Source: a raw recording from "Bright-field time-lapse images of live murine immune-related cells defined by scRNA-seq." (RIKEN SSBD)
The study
The depositors filmed single live mouse cells, then isolated each with an automated cell picker and profiled it by single-cell RNA sequencing, which assigned its type. One set covers three cell lines (T cell, leukemia, hematopoietic progenitor), the other primary blood mononuclear cells (CD4+ T, CD8+ T and B cells).

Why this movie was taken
It is one of many recordings made to pair label-free movies with sequencing-defined cell types; it was not chosen for any event. The cell was assigned to the T cell line; the three lines were probably imaged as a mixture (inferred from the file name). Greyscale bright field, Nikon Ti2-E, 20x objective, one focal plane, single panel. There is no reporter: brightness is optical contrast and depends on focus. 30 frames, 1 min apart, 0 to 29 min. The field is a 32 x 32 µm crop, enlarged 4x from 100 x 100 pixels (0.08 µm per pixel as shown; fine detail is interpolated), with fixed contrast and no averaging. The crop appears re-centred on the cell in each frame, so travel cannot be read. No treatment or control is recorded; medium, temperature and substrate are unknown.

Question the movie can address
Do the cell's outline, size and internal texture change over 29 min, and if so, how and when?

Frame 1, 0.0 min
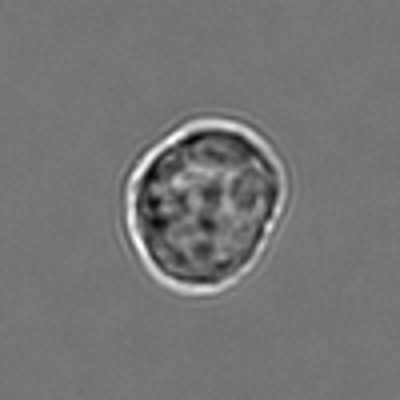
This is a single cell of a mouse T cell line, a proliferating lymphoid cell that grows largely in suspension. In such cells an actomyosin cortex beneath the plasma membrane sets tension and keeps an unattached cell round, and local weakening of the cortex or new actin assembly lets it bleb, ruffle or polarize. A large nucleus usually fills most of the volume, leaving a thin layer of cytoplasm with mitochondria and vesicles. The cell was later typed by its RNA, so the movie asks how much its outline, size and internal texture vary over half an hour without any recorded stimulus.

At the start the cell is compact and unpolarized, about 12 by 14 µm, larger than a resting mouse lymphocyte typically is and in keeping with a cycling line. Its continuous, sharp boundary suggests an intact membrane, and it has no uropod, lamellipodium or obvious bleb. The slightly flattened sides suggest that cortical tension is not quite uniform, or that the cell touches the substrate unevenly. The interior is mottled with dense and light patches, probably chromatin, nucleoli and organelles superimposed, since no nuclear envelope can be traced with confidence. Nothing indicates division or death, but one focal plane cannot settle the cell-cycle stage.

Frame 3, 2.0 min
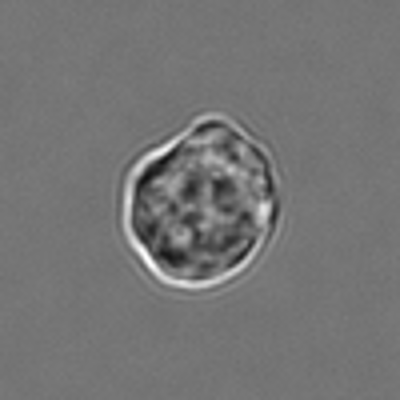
The cell is actively remodelling its surface rather than resting as a sphere: within two minutes it pushes out a broad, blunt bulge at one end of its long axis. At 1 min that end is still rounded, while the opposite end is slightly indented. By 2 min the indentation has smoothed out and the bulge stands about 1 µm proud, with a shallow concavity on one flank and a straightened edge on the other. Overall length and width barely change, so the cell is probably redistributing cytoplasm rather than swelling.

Cortical contraction beside a weaker patch could squeeze cytoplasm outward as a bleb, or actin assembly could push the membrane directly; the broad base and one-minute sampling do not separate these. The dense interior patches cannot be matched reliably from frame to frame, suggesting organelle movement, cell rotation or a focus shift. Rolling could also bring an existing bulge into profile. One bulge is not yet stable polarity.

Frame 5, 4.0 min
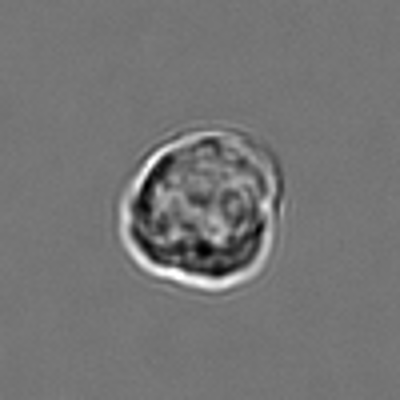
The cell spreads its single bulge into a broad lobe and then largely takes it back, so the protrusion lasts minutes and has not become a lasting front. At 3 min the bulge has widened sideways into a smooth, faint-edged cap, with a small notch where it meets a straightened flank. By 4 min the cell is rounder, about 13 µm each way, and only a shallow cap remains along the shoulder, with a second contour beneath its edge and an indentation at its end.

A bleb could do this, its cortex rebuilt by actin and myosin beneath the membrane, but the lobe is large and slow for one: in Arp3-depleted mouse killer T cells, blebs are about 3 µm wide, expand in roughly 19 s and retract in roughly 32 s (PMC7028084). A ruffle folding back, or the lobe rotating out of profile, would look similar. A dense crescent, begun at 3 min, now lines the side opposite the original bulge. It lies just inside the brightest part of the cell's edge, so a steep or defocused flank explains it at least as well as displaced organelles. A ring-like body 2–3 µm across, possibly a nucleolus or vacuole, lies near the shoulder. The outline remains continuous, with no sign of lysis.

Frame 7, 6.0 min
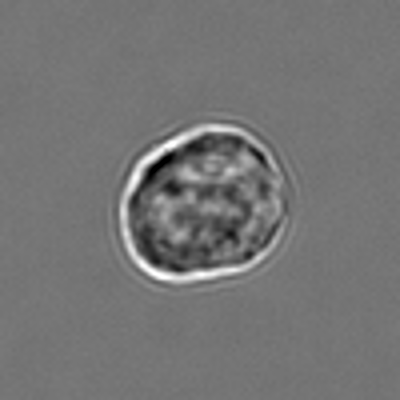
The cell finishes taking back its lobe, and small deformations of its surface continue. By 5 min the indentation beside the cap has smoothed out, so the cortex there has probably been rebuilt and pulled level. In the same minute a low peak, roughly 1 µm high, rises next to the former cap. By 6 min it has flattened into a rounded shoulder, while the neighbouring side bulges slightly behind a thin, faint edge and the opposite flank straightens. The cell still measures about 13 µm across, so there is no clear swelling.

Brief shape changes in nearby places suggest local shifts between cortical contraction and weakness, though small ruffles or rolling of an uneven cell remain possible. None has become a stable front.

The dense crescent seen at 4 min is weaker but still in place at 5 min; by 6 min the densest band lies along a different flank, again just inside the cell's brightest edge. A band that moves with the bright edge is more likely to follow the tilt or height of that flank than to mark a lasting organelle-rich pole.

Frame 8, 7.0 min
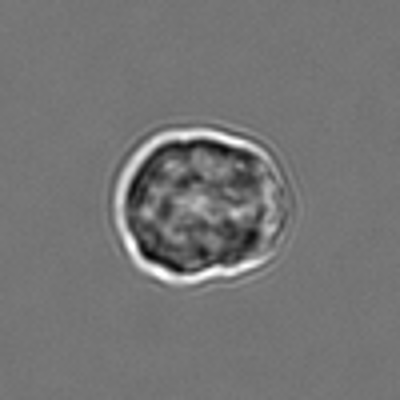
The cell turns the slight bulge seen at 6 min into a better-defined broad cap on the same side, so this protrusion has lasted at least a minute. A pale band 1–2 µm deep now separates its thin, faint edge from the denser, mottled cell body, although the side has moved outward by less than about 0.5 µm. Such a band suggests cytoplasm poor in large organelles, as expected in a bleb or a thin actin-rich lamella. However, this side's edge has been fainter than the opposite one since 1 min, so a rim that tilts or lies at another height could also look pale.

The flanks leading to the cap dip inward, with a small notch on one side and a shallow concavity on the other. Cortical contraction there could be pushing cytoplasm into the cap, but the frames do not show force. Meanwhile, the flank that was straight at 6 min rounds out. The cell remains about 12.5 by 14 µm, favouring redistribution over swelling. The internal patches again cannot be matched, so rotation remains possible, and one minute of persistence does not establish a leading edge.

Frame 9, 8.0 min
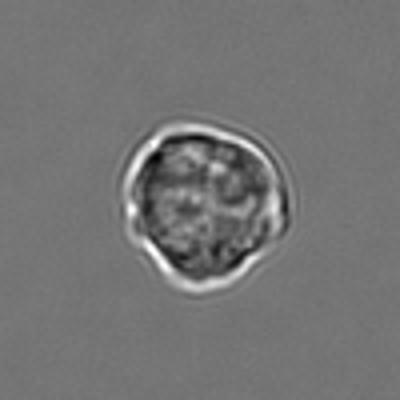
The cell narrows its broad cap within a minute while deforming at several other places, so again no leading front forms. Firm edge now replaces the cap along one flank, and a narrow, faint-edged remnant persists on the same side, ending in a small step beside a concave flank; the remnant still stands nearly as far out as the cap did. Across from it, a small, thin-edged bulge now sits against a notch and a straightened flank, and the surface between these two sites projects as a blunt wedge.

Thin-edged bulges on opposite sides at once suggest that the cortex is yielding or extending locally in more than one place, rather than being organized along one front-to-rear axis. Cortical contraction along the straight flanks could displace cytoplasm into the wedge and bulge, though ruffles or rolling could give similar profiles. The cell measures roughly 13 by 14 µm; it lengthens across the cap axis by about 0.7 µm while the cap axis barely shortens, which shows reshaping, though one plane cannot measure volume. The interior is rearranged beyond matching, so rotation or a focus shift remains possible.

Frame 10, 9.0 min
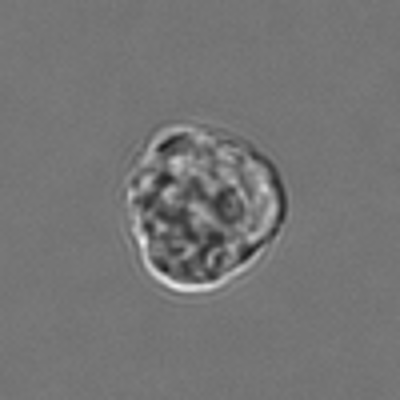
The cell keeps deforming at several sites, and the side that carried the earlier cap is again edged by a broad, smooth arc. The narrow remnant there at 8 min has given way to a thin-edged cap with a paler band behind it, so this region may be repeatedly prone to yield or extend. Across the cell, the small bulge and its notch have largely smoothed out, consistent with cortical repair, and the wedge between the two sites is blunter. A new rounded bulge about 4 µm wide stands on a shoulder that was smooth a minute ago, beside a slightly indented flank.

The cell remains about 12.5 by 13 µm, with no clear swelling. Much of its bright rim has faded and the interior looks coarser, so rolling or a focus shift probably contributes to both the broader cap and the new texture. A ring-like body 2–3 µm across is clear near the cap, much like one on the same side at 4 min, so it may be one body coming back into view; it could be a nucleolus, a vacuole or overlapping organelles.

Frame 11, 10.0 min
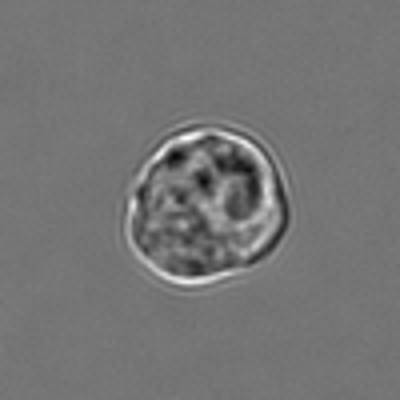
The cell takes back its newest bulge within a minute and becomes rounder, while the thin-edged cap on the opposite side persists. The shoulder where the bulge stood at 9 min is now a smooth, gently sloping flank, as expected if actin and myosin rebuilt the cortex there. The cap still has a thin edge and a pale band behind it, but it now projects most toward one end, where it meets a shallow concavity. This side stands no further out than in the first few minutes, although its edge has looked thin since 7 min. It may therefore be a favoured site of cortical yielding or actin assembly, or simply a flank that tilts out of focus; it is not a stable front. The cell is about 12.5–13 µm each way, with no clear swelling.

The ring-like body near the cap probably persists as an oval about 3 by 4 µm, now partly bordered by a dense arc. That size makes a vacuole or overlapping organelles somewhat likelier than a single nucleolus. The bright rim has returned around most of the cell and the dense patches have rearranged, so focus or tilt probably changed too.

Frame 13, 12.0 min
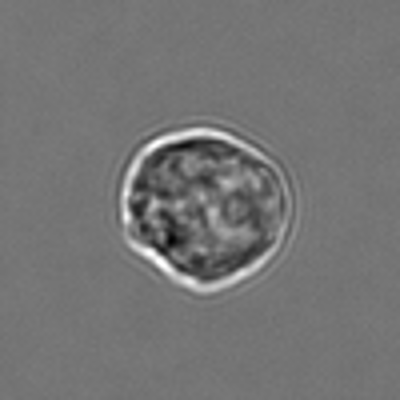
The cell pushes its favoured side slightly outward again and holds it there, while the opposite flank tightens. At 11 min the cap is broad, with a thin edge, a pale band 1–2 µm deep and faint arcs running parallel inside it. Such arcs could mark successive cortex positions or folded membrane, though diffraction can produce similar lines. By 12 min the pale band has largely gone and the concavity beside the cap has filled out, but the edge stands about as far out as before, as expected if cytoplasm fills the cap rather than the cap being withdrawn; a focus change could also hide the band. Across the cell, a slight dent at 11 min becomes a straight, indented flank between two blunt corners. Local actomyosin contraction could do this, but substrate contact or rolling remains possible. The cell is about 12.5 by 13.5–14 µm, with no clear swelling.

A ring-like body 2–3 µm across probably persists near the cap, although its dense border has gone. If it is the same body, its steady position argues against wholesale rolling since 9 min and makes repeated remodelling of one cortical region likelier. Its smaller apparent size leaves a nucleolus plausible again. This side is still extended unsteadily, so stable polarity is not established.

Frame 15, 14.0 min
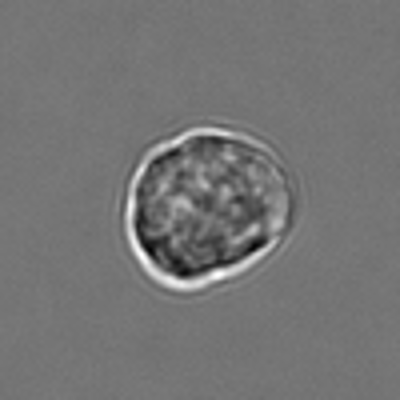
The cell releases the tight flank within a minute and keeps its favoured side pushed out. By 13 min the indented flank and its two blunt corners have become a smooth convex arc, so a contracted cortical patch there probably relaxed, although loss of substrate contact or rolling could look the same. The cap's edge is faint and uneven at 13 min. By 14 min it again bounds a pale band about 1 µm deep, without standing further out, while a shallow notch forms at a distant shoulder and the flank leading to the cap flattens. The same side has now been remodelled repeatedly since 7 min, suggesting a weak bias rather than a committed front.

Dense material lies beneath the newly rounded flank in both frames, perhaps organelles or cytoplasm filling the space; because it lies just inside the cell's brightest edge, a steep or defocused flank could produce much of its darkness. The ring-like body can no longer be followed near the cap, which weakens my earlier argument against rolling. The cell is about 12.5 by 14 µm, with a continuous edge and no clear swelling.

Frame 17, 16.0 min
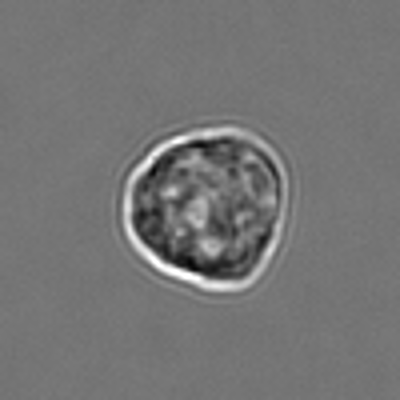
The cell gives up its favoured cap and pushes out a neighbouring shoulder, so the site of outward deformation shifts within two minutes. At 15 min the cap narrows to a blunt, faint-edged end while the cell keeps its size of about 14 by 12.5 µm, and a rounded shoulder rises on the previously flattened flank. By 16 min the cap is gone, its side is bounded by a continuous, well-defined edge, and the shoulder has sharpened into a blunt corner between two straightened flanks. The cell is again about 13 µm each way, which favours redistribution over growth.

Rebuilding of the cortex beneath the cap, with contraction along the flanks, could have displaced cytoplasm into the corner; tilt or rolling could produce a similar switch. The loss of the cap further weakens the case for a committed front. Pale bodies roughly 2 µm across now stand out in the interior, perhaps vesicles or nuclear regions, but none can be traced reliably from 14 min and focus may have revealed them.

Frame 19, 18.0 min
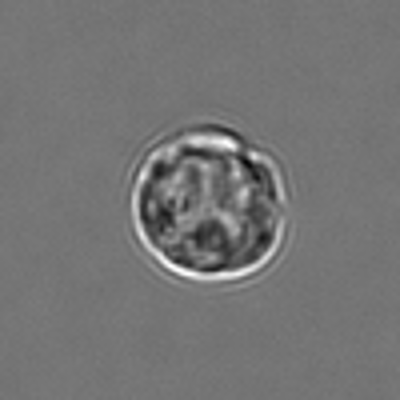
The cell rounds up along most of its surface while raising a distinct cap on the side roughly opposite the 16 min corner. At 17 min the corner is blunter, and a second shoulder stands out between a slightly indented flank and a straightened one. By 18 min both have merged into a smooth arc, as expected if cortical tension evens out there. The cap, about 6 µm wide and 1–1.5 µm deep, forms within that last minute and ends at a sharp notch.

A dense line separates the cap's pale band from the cell body. In blebs of other cells, membrane lifts off and briefly leaves the old cortex behind as an actin scar (PMC5532237), so this profile makes a bleb somewhat likelier than a ruffle. The cap's reversed edge contrast also suggests it lies at another height, so a tilted fold remains possible.

The cell measures about 12.5 µm across, slightly less than before, perhaps because some volume has moved out of plane. Two pale bodies seen at 16 min are still recognizable at 17 min, one of them in the same place, which argues against wholesale rolling over that minute. By 18 min both are lost, and a dense round body nearly 3 µm wide appears opposite the cap, possibly a nucleolus or clustered organelles.

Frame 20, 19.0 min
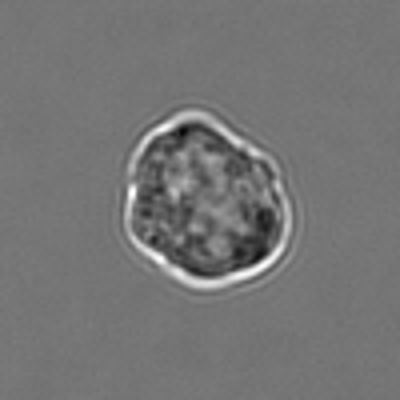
The cell switches within a minute from nearly round with one cap to a blunt polygon, so its surface is again being deformed in several places. A rounded peak now stands near where the cap was, between a straightened flank and a gentle dip. The cap's pale band and inner dense line are gone, and mottled material reaches the peak's well-defined edge. A bleb rebuilding its cortex as cytoplasm fills it would look like this, but so would a tilted fold coming into focus.

A small shoulder persists beyond the straight flank, and the roughly opposite side becomes flat and slightly indented, perhaps through local actomyosin contraction.

The cell now measures about 12.5 by 14.5–15 µm, and its profile covers roughly 15–20% more area than at 18 min. That is slightly more than in any earlier frame, but too abrupt for growth, so flattening or reorientation is likelier, and it supports out-of-plane volume at 18 min. The dense round body is no longer recognizable; a dense crescent lies along one flank instead, so rotation or a focus change probably contributes.

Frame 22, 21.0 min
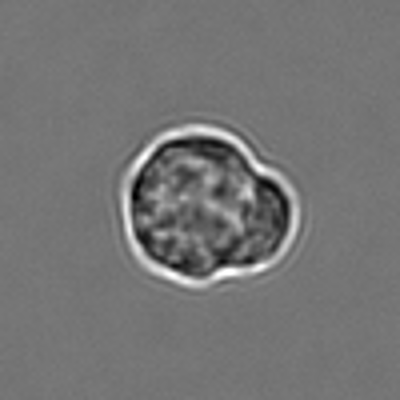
The cell gathers its scattered deformations into one large lobe, the clearest division between body and protrusion so far. By 20 min the 19 min peak has relaxed into a smooth arc, while a dip deepens beside the nearby shoulder and the surface beyond it bulges behind a faint edge. By 21 min that bulge is a rounded lobe roughly 9 µm wide at its base, with a second notch on its other side. The cell is about 14 by 13 µm, much as at 20 min, which favours redistribution over growth.

Paired indentations suggest actomyosin contraction around the lobe's base, perhaps squeezing cytoplasm into it; folding or rotation remains possible. Mottled material fills the lobe, so it is no longer a pale, organelle-poor cap. A pale, curved boundary between lobe and body may follow the nuclear edge, with the nucleus left behind. The lobe's much smaller size and the lack of recognizable chromosome masses argue against cytokinesis. One minute of this shape cannot establish polarity.

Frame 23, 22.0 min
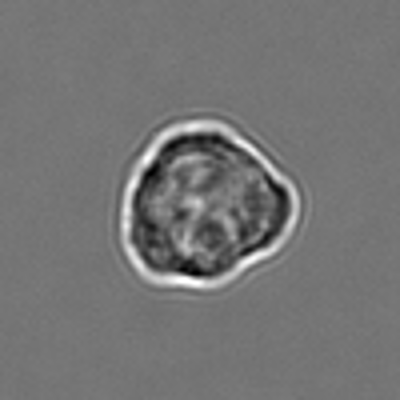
The cell loosens the constriction around its lobe within a minute but does not pull the lobe in, so body and protrusion merge into a blunt, asymmetric wedge. The deeper notch opens into a nearly straight flank, while the opposite one becomes a shallow concavity. The lobe's end narrows to a rounded corner, yet the cell still measures about 14 by 13 µm. Relaxing actomyosin at the lobe's base, with body contents moving into the gap, would explain this better than simple retraction; rotation could also hide the notches.

A slight new dent in the surface away from the lobe suggests that contraction continues elsewhere. The pale boundary at the lobe's base has vanished, which weakens my reading of it as a nuclear edge held behind the lobe. A dense round body about 3 µm wide now appears within a paler surround, possibly a nucleolus. It matches the one at 18 min in size and lies in much the same place, so it may be the same body returning to focus, but it could not be followed in the minutes between. The wedge keeps a direction for another minute, too briefly to establish polarity.

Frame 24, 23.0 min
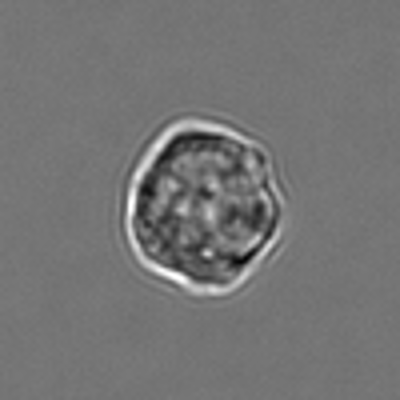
The cell withdraws most of its wedge within a minute, so the direction it held from 21 to 22 min does not become a lasting axis. The wedge's rounded end is replaced by a low, pointed corner, and the cell shortens along that axis from about 14 to 12.5 µm while lengthening slightly across it, to about 14 µm. Actomyosin contraction could have drawn cytoplasm back into the body, though the wedge may partly have tilted out of the focal plane.

The withdrawn side is now irregular: a small, thin-edged shoulder and a shallow dip adjoin the corner, where a bright line runs about 1 µm inside the faint edge. This double contour could be membrane folded during retraction or a shallow new bleb over older cortex; diffraction at a sloping edge could mimic either. Elsewhere, one end bulges bluntly beside a straightened flank.

The dense round body is no longer recognizable, and a bright spot about 1 µm wide, possibly a vesicle or lipid droplet, appears instead, so rotation or focus remains a contributor.

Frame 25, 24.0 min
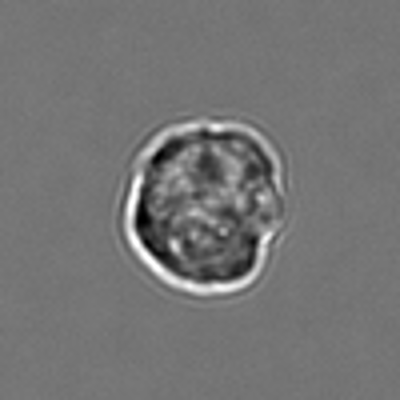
The cell confines its deformation to one small site and rounds up almost everywhere else. The low corner on the withdrawn side gives way to a faint-edged bulge about 4 µm wide and less than 1 µm high, which ends abruptly at a sharp notch on one side. The straight flank beyond the notch becomes a rounded shoulder, the flank on the bulge's other side fills out, and the dip beside the blunt end smooths, as expected if cortical tension evens out there.

The bulge's thin edge, next to a firm rim, suggests a weakly supported patch of cortex, perhaps bounded by contraction at the notch. The inner contour seen at 23 min is gone, and the notch now lies near its former position, so the outer layer may have partly withdrawn. A small bleb or a tilted fold still fits.

The cell remains about 12.5 by 14 µm, with no clear swelling. Two small bright bodies now stand out inside, but neither can be matched confidently to the earlier spot.

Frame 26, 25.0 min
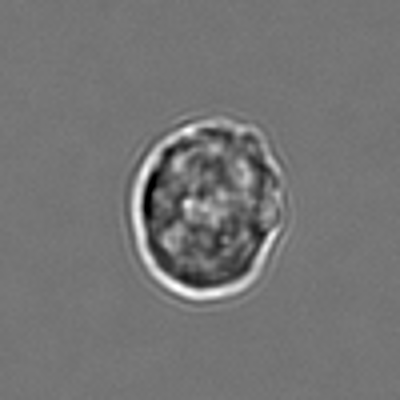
The cell holds its small surface bulge and widens it, while the rest of its outline becomes a smooth oval. The bulge now spans about 5 µm, and a dense line sets off a pale band roughly 1 µm deep behind its thin, uneven edge. The sharp notch opens into a straight, slanting flank, so any local contraction there has probably relaxed or spread along the flank. At the bulge's other end, the rounded shoulder flattens and leaves a small corner beyond it.

The dense line could be older cortex beneath lifted membrane, as at 18 min, which would fit a shallow bleb being renewed; a fold or a sloping, out-of-focus edge remains possible. Its appearance weakens my 24 min suggestion that an outer layer was withdrawing. The opposite side is smoothly rounded, as expected under even cortical tension.

The cell measures about 12 by 14 µm, slightly narrower and longer, which favours reshaping over swelling. The bright internal bodies cannot be matched, so tilt or focus probably contributes.

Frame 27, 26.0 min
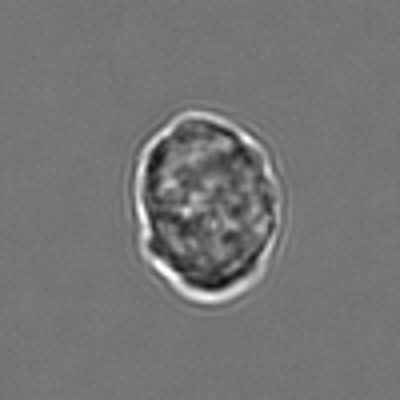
The cell takes back most of its renewed bulge within a minute and deforms elsewhere, becoming longer and slightly narrower, about 15 by 11.5 µm. The dense line and pale band have gone, and mottled material now reaches a nearly level but still faint edge, as expected if cortex is rebuilt beneath a bleb and cytoplasm fills in behind it.

The opposite side, a smooth arc at 25 min, now carries a small corner below a shallow dent, while one end pushes out as a blunt cap beside a slight dip. Actomyosin contraction along the sides could squeeze cytoplasm toward the ends, which would fit elongation with narrowing, though tilt could also lengthen the profile. This is the most elongated outline so far, but neither end looks like a lasting front.

A small bright body, possibly a vesicle or lipid droplet, probably keeps its place near the cell's middle. If it is the same one, wholesale rolling is less likely over this minute, although the surrounding texture has rearranged.

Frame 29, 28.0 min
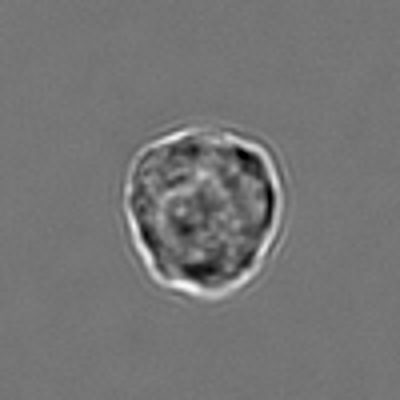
The cell shifts its outward push from one end to the other and then draws most of it in. By 27 min the blunt cap has rounded off, leaving only a faint, tiny nub, and the corner and dent on the flank have smoothed. The opposite end pushes out an off-centre lobe about 7 µm wide, beside a sharp notch with a dense line running inward from it. Dense material at the lobe's base and a paler zone beyond it suggest cytoplasm entering a bleb, perhaps squeezed by contraction at the notch, though a fold could look similar.

By 28 min the notch is gone and only a low peak beside a shallow dent remains, fitting cortical repair and retraction. The cell shortens from about 15 to 13.5 µm while its width stays near 12–12.5 µm, so some volume may have moved out of plane. The elongation was thus transient, not polarization.

A pale inner arc around a dense spot could mark part of the nuclear edge and a nucleolus, but a focus change may have revealed it.

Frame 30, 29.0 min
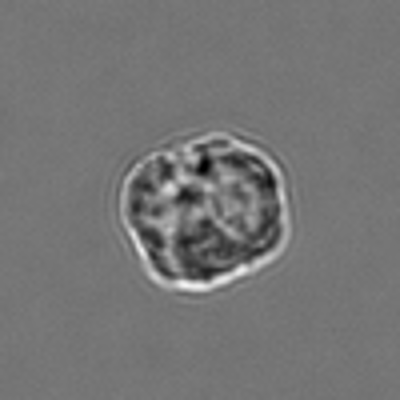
The cell ends the movie still remodelling its cortex: within a minute its long axis switches by roughly a right angle, to about 13.5 by 12.5 µm, which favours redistribution or reorientation over swelling. The low peak and dent are gone, and a straightened, slightly indented flank now runs between two blunt corners, perhaps under local actomyosin contraction. Across the cell, where the edge was faint at 28 min, a shallow bulge about 3 µm wide has an inner contour up to 1 µm beneath its edge. It adjoins a small dent with a dense spot inside, fitting either lifted membrane over older cortex or a fold.

The arc and spot I likened to a nuclear edge and nucleolus cannot be matched, weakening that reading; a new oblique pale line could be a nuclear boundary or surface crease.

Over 29 min, the cell reshapes repeatedly without clear net growth, lysis, division or lasting polarity. The interior varies too, but focus and rotation prevent separating organelle movement from changing view.

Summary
This cell of a mouse T cell line probably keeps its shape through an actomyosin cortex whose contraction and local weakness set where the surface yields; neither actin nor force is visible here. Over 29 min it reshaped almost continually, without settling into a front and rear. It started as a compact oval, pushed out a blunt bulge by 2 min and mostly withdrew it by 4 min. One side carried a cap at 7 min, stood furthest out again at 12–15 min and lost its cap by 16 min, with deformations elsewhere at 8–9 min. The cell was nearly round with one cap at 18 min, formed a large notched lobe at 21 min and drew most of it back by 23 min. A small bulge was renewed at 25 min, the cell elongated briefly at 26 min, and it ended as a blunt, dented polygon. Three other cells of the line, filmed in the same way, also reshape from minute to minute, so this restlessness is not peculiar to this cell. Most protrusions changed within one to three minutes. Blebs are possible, but in Arp3-depleted mouse killer T cells they are about 3 µm wide and finish in under a minute (PMC7028084), so the broad lobes are large and slow for blebs; ruffles, folds or rolling could contribute. There was no division or lysis.

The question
The movie answers this partly. The outline clearly changes, repeatedly and on a scale of minutes: compare the oval at 0 min with the wedge and thin-edged sides at 8 min, the blunt corner at 16 min, the double edge at 23 min and the indented polygon at 29 min. Size shows no net change from start to end. The profile jumps by roughly 15–20% between 18 and 19 min and stays about 5–9% larger on average than before, until it shrinks back at the end; flattening or reorientation explains so abrupt a step better than growth. Dimensions stay mostly within 12–14.5 µm, reaching about 15 by 11.5 µm at 26 min, but one plane cannot measure volume. Internal texture changes in nearly every frame, yet its cause is unresolved, because organelle movement, rotation and focus cannot be separated. Dense crescents follow the brightest part of the edge, so they probably report the height or tilt of that flank more than organelle position. No internal body could be followed throughout, but a ring-like body recurs on one side at 4 and 9–12 min, and pale bodies survive from 16 to 17 min, so the cell was not rolling steadily.

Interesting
1. The cell repeatedly deforms one side: caps at 7 and 12–15 min, the lobe at 21–22 min and a bulge at 23–25 min all lie there. This could be a cortical weak spot or weak polarity. However, that side's edge was also the faintest from 1 min through about 18 min, so a lasting tilt or uneven substrate contact could bias it. My confidence is low to moderate. Labelling F-actin, myosin and ezrin in three dimensions, with a surface mark to track rotation, would test it.

2. Some bulges show a second contour beneath their edge (4, 18, 23, 25 and 29 min). This could be membrane lifted off older cortex, as in blebs, or a fold. Confidence is moderate for a real layered structure, low for blebs. Membrane and actin reporters filmed every second or two, with and without a myosin inhibitor, would distinguish these.

3. Notches flank the large lobe at 21 min and open as it merges with the body at 22 min. Contraction at its base may drive cytoplasm outward. My confidence is low. Myosin imaging with local laser ablation of the cortex would test it.

